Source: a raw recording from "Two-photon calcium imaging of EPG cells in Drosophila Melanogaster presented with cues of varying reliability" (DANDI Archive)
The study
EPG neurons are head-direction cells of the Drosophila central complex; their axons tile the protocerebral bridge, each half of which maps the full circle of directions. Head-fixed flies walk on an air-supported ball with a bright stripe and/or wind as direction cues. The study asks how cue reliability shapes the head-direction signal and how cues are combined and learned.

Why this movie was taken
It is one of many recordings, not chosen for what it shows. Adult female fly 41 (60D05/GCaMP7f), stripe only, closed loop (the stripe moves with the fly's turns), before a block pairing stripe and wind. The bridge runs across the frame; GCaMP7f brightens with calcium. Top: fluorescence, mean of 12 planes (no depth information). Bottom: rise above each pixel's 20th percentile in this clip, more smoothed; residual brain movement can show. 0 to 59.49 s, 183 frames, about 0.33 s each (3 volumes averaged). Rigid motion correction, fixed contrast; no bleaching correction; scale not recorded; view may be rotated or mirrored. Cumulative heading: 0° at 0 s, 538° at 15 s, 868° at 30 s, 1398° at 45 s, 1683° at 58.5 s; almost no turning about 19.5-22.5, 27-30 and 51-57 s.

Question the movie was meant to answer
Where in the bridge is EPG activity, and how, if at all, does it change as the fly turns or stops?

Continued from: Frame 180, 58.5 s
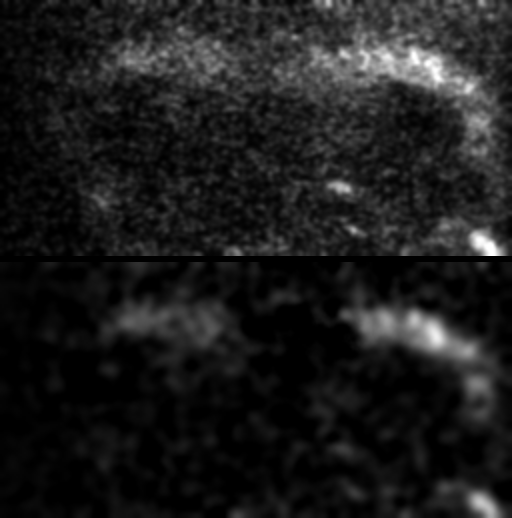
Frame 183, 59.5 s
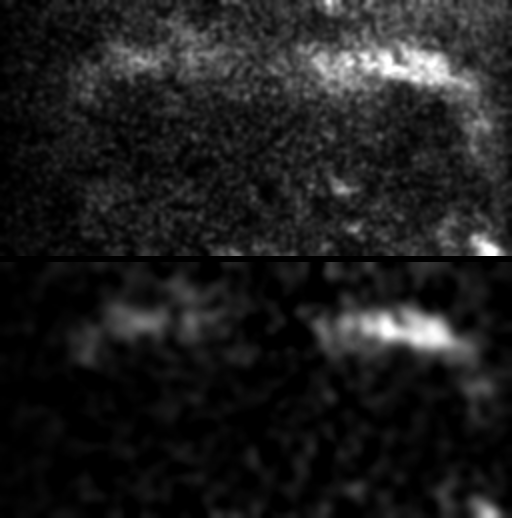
The EPG bump finishes its jump into the middle of the map, strengthens, then slows. By 58.8 s the outer-end remnant of the brighter half has fallen by half, and the middle lobes have brightened strongly. At 59.2 s a weaker edge reaches inward; from then the peak barely moves, and slight dimming of the inner side by 59.5 s is within flicker. The copy shifts laterally and starts around the bend in the other half, so both halves agree.

The remnant's rapid loss supports the view that it was lingering calcium or averaging during a fast shift. Renewed PEN drive probably pushed the bump, while inhibition cleared the trailing side. Heading is not given after 58.5 s, but by 58.8 s the bump is back in line with the last value.

Across the clip the bump stays within about 30° of one fixed relation to heading in three quarters of the frames, so the offset is largely stable. It fell 80° or more behind before 7.5, 15.4 and 41 s, each time while the fly turned at 40-90° per second through a similar range of headings, and it drifted ahead in the pause near 22 s. Each error was corrected within about two seconds, which favours anchoring by the stripe over pure integration of turns.

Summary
EPG neurons hold head direction as one bump on a ring, shown once in each half of the bridge. From other work, recurrent excitation and inhibition maintain the bump, PENs shift it during turns (PMC5440168), and ring neurons anchor it to the stripe. Here GCaMP7f began beside the midline of the brighter half, with a faint copy at the other half's outer end. Both copies mostly moved in one sense along the bridge, wrapping at about 2-7, 25-27 and 47-51 s. The bump fell behind a turning fly and then caught up in a jump before 7.8 s, and again near 15.4 s, where the direction of the step is unclear. Near 40 s it missed a fast turn and slid backward to the correct direction by 42 s. It also reversed briefly, by about 60°, after 31.4 s. It faded and drifted ahead in the pause near 20-23 s, then returned. It stayed split across the map's ends at 27-29.4 and 51.3-57.5 s, then advanced and brightened into the middle by 59.5 s. Input from PENs and the stripe was inferred, not imaged.

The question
The movie answers this. EPG activity sits in one compact region of each half, or straddles the ends of the map. It rotates around the bridge as the fly turns. Against heading sampled every 1.5 s, the bump is within about 30° of one fixed offset in three quarters of the frames, a delay of 0.5-0.75 s fits best, and part of that is calcium kinetics and averaging. Tracking is close at 8-11, 17-20, 24-31, 33-39 and 43-57 s. It fails when the bump lags by 80° or more before 7.5, 15.4 and 41 s. When turning stops the bump keeps its place at 27-30 and 51-57 s, but weakens and drifts near 20-23 s. Frames at 0.0, 34.3 and 59.5 s show paired positions; 27.1-29.4 and 51.3-56.2 s show holding; 39.9-41.8 s shows the backward slide. Holding with a stationary stripe cannot separate internal memory from vision.

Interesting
1. The large lags came when the fly turned at 40-90° per second through a similar range of headings, roughly 20-210° from the start; slower passes at 22-30 and 47-51 s tracked better. In a similar set-up the display leaves a 90° gap behind the fly where the bar is invisible (PMC10881393); whether that holds here is not reported. If so, PEN integration alone may run with low gain in the gap, and the reappearing stripe may reset the bump. The lags are fairly sure, the cause is a guess. Compare lag with stripe position at full rate, and with darkness.

2. Near 40-42 s the bump went backward although the fly turned forward, and afterwards pointed the right way with a lap missing. Once the lag nears half a circle, a correction may take either way round. The reversal is sure in both halves; a counter-turn hidden between heading samples is unlikely. Test with imposed stripe jumps just under and over 180°.

3. Bump brightness followed its position in the bridge far more than turning speed: position explained about 79% of its variation, and speed added about 1%. Uneven expression or sampling is likeliest, so brightening during movement is weak evidence for a gain change, although EPG amplitude rises with turning speed in other flies (PMC5440168). Dimming as turning stopped near 20 and 38 s may still be partly real. Normalise each glomerulus to a calcium-insensitive reference, then regress on forward speed, turning and position.

